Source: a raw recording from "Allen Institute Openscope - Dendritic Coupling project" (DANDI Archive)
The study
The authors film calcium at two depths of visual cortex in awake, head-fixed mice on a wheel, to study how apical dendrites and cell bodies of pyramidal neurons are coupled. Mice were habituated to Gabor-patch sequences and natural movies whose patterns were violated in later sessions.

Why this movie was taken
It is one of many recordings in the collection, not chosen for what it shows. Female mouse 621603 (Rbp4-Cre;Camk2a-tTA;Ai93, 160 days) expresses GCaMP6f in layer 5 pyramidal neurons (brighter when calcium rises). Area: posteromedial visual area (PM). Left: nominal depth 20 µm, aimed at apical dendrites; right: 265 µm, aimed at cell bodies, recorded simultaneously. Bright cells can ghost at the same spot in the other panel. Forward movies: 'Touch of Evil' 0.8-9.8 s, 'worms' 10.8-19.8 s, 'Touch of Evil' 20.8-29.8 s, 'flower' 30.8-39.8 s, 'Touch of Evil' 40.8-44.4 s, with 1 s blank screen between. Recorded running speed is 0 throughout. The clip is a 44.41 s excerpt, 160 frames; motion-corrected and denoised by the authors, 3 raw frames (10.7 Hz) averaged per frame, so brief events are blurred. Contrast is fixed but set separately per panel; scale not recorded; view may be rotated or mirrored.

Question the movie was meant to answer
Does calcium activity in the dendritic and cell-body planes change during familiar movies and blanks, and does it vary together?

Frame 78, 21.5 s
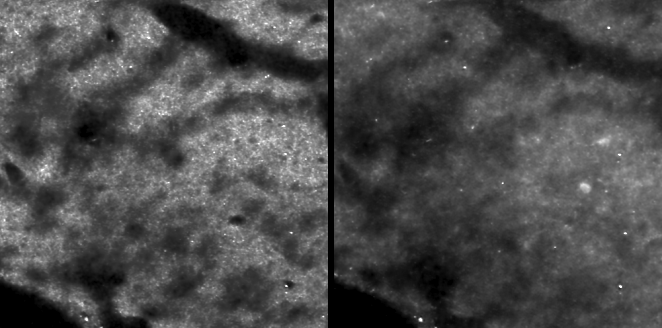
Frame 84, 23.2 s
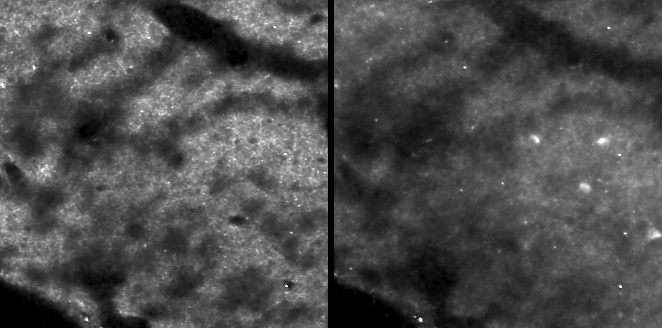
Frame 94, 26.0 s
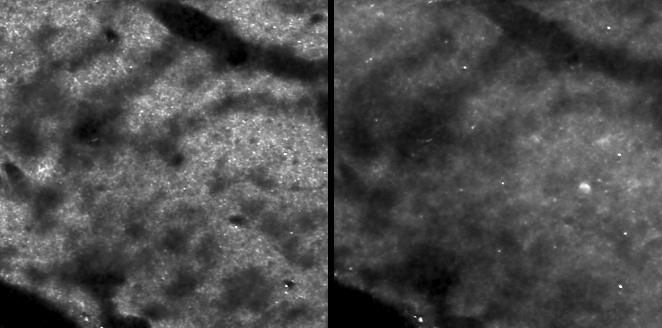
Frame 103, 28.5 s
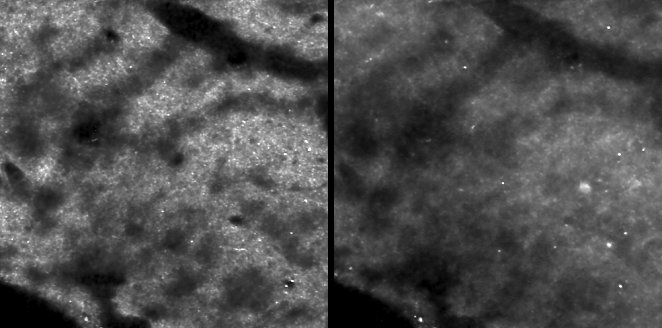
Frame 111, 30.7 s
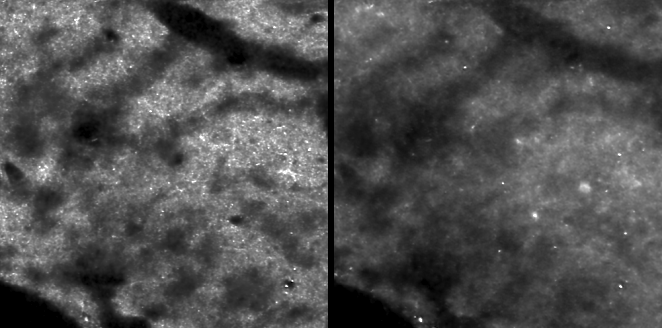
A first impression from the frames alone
One deep site may fire in the blank screens after two different films. Seen: the deep site that rose at 20.1 s and peaked at 20.4 s and the 'separate patch' at 30.7 s seem to lie at the same place, slightly to one side of the comma-shaped site at 23.2-24.0 s. The notes treated them as unrelated. Both events fall in a blank, starting about 0.3 s after 'worms' ended and within about 0.9 s of the end of 'Touch of Evil'. Inference: this could be an offset response, an expectation of the next film (the mouse is habituated to the sequence), or spontaneous firing. An offset or expectation cell matters in a study of familiar and violated sequences. Against it: no clear event was noted in the blanks starting at 9.8 or 39.8 s, the two latencies differ, and the position match is by eye.

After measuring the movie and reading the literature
Two neighbouring spots, not one blank-screen cell
The two flashes thought to come from one brain-cell spot firing whenever a film ends come from two different neighbouring spots, each flashing strongly once in this 44-second clip, so there is no evidence here for a cell that responds to blank screens.

The question was whether one deep-plane structure in area PM fires in the blank after two different films, as a cell signalling film offset or expectation might. It does not: 0 of the 2 events share a site. The test that would settle any blank preference, the whole session aligned to every film boundary, cannot be run on this excerpt.

Both flashes are genuine. Site A peaks in frame 74 (20.4 s), shortly after 'worms' ends; site C fills frames 111-112 (30.7-31.0 s). Their fitted centres lie 5.1 px apart. An A-like source injected at C's brightness into 138 quiet frames never moved more than 0.65 px. Nine pairs of repeat events within 2.2 px correlate at 0.79-0.97; A and C score 0.09, like three other pairs of close but different sources. Scaling A to fit C leaves 72% unexplained. Lateral shift is at most 0.1 px, neither site is clipped during its event, and no superficial event matches.

Some measurements are less tidy. Each site reads about +20 during the other's peak, near what blur and neuropil give. Component analysis separates the sites only with four components. Deep texture changes slowly over the clip, so a small depth drift is not excluded, although there is no step and A reappears at its own place at 41.3 s.

The timing argument is weak. Frames average about 0.28 s, so C straddles 'flower' onset at 30.8 s; it coincides with another deep site and the strongest superficial burst of the clip. A's baseline was already raised before 'worms' ended, and its weaker event at 41.3 s falls inside a film. Neither site has a transient in the blanks at 9.8 or 39.8 s. In the deep plane 3 of 28 onsets fall in blanks, 10.7% against 11.3% of the time; 0 of 4 other recordings is significantly enriched, though V1 comes close (p 0.07). Film-locked firing is detectable: an edge site fires about 2.5 s into 3 of 3 'Touch of Evil' starts.

Seen: two distinct, sparsely active sources. Inferred: obliquely cut layer 5 apical dendrites. Untested: what drove either. Two branches of one neuron remain possible, although layer 5 branches usually co-fire (PMC6974354).

The record reports no such site and no paper for this dandiset was found. Gray-period activity after trained sequences is known in layer 2/3 of V1 (PMC10849505); nothing here adds to it. The finding meets its own refutation criterion: the two events come from different pixels.

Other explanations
1. One offset or expectation cell (about 2%): needs one source. 0 of 2 events share a site; neither site has a transient in the blanks at 9.8 or 39.8 s, and A fires weakly during a film.
2. Two branches of one cell, or one oblique process whose bright part shifts (about 5%): both lie on one diagonal and each rises slightly in the other's event. Against: those rises are near what blur and neuropil give. Not excluded without 3D morphology.
3. Depth shift of one source (about 1-2%): lateral shift ≤0.1 px. Deep texture correlation between frames 72-76 and 110-113 is 0.833, among the lowest of the epoch pairs, so slow change cannot be wholly excluded; but other epoch pairs far apart score 0.83-0.88 too, there is no step, and A returns to its own place at frame 149.
4. Superficial crosstalk (about 1%): no matching left event.
5. C as a response to 'flower' onset or part of a network event: open. Superficial activity is highest in the clip in frames 111-112; the superficial blank enrichment (0.40 of 15 events, p 0.037) may largely reflect that burst (inference) and is not significant in the other 4 movies.
6. A alone as an offset response to 'worms': 1 trial; its early baseline rise speaks against a pure offset response. Untestable here.

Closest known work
Nearest opened: PMC10849505 (passages): layer 2/3 V1 cells during trained grating sequences show raised activity at an expected but omitted element and temporally specific activity in the gray intersequence period. Same: activity timed within gray periods after familiar sequences. Differs: layer, area, hundreds of repeats. Left as new here: nothing.
PMC6974354 (opened, passages): layer 5 soma, trunk and tuft calcium highly correlated, branch-specific activity rare; bears on rival 2.
PMC10860604 (opened, passages) and PMC10192216 (opened, passages): earlier OpenScope Gabor-violation data; no match in passages read.
PMC12953763 (not opened, abstract): auditory omission responses distinct from offset responses.

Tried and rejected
As causes of the displacement: lateral motion, saturation, crosstalk, centroid noise rejected; depth shift judged unlikely. Blank enrichment of deep events: none significant. NMF gave ambiguous support and is not relied on. Next-day alignment of the same field (deep shift about 4.2, 5.7 px) was too approximate for identity. Film-locked activity is detectable: one edge site (656, 234) peaks about 2.4-2.7 s into 3 of 3 'Touch of Evil' starts at +82, +108, +124.
Processing: averaging 3 raw frames blurs timing by about 0.28 s and makes C's blank assignment uncertain; authors' denoising and the 496-to-328 shrink could blur two sources together but would not be expected to split one into two repeatable positions (inference). The 44 s excerpt can create an apparent blank preference by chance.

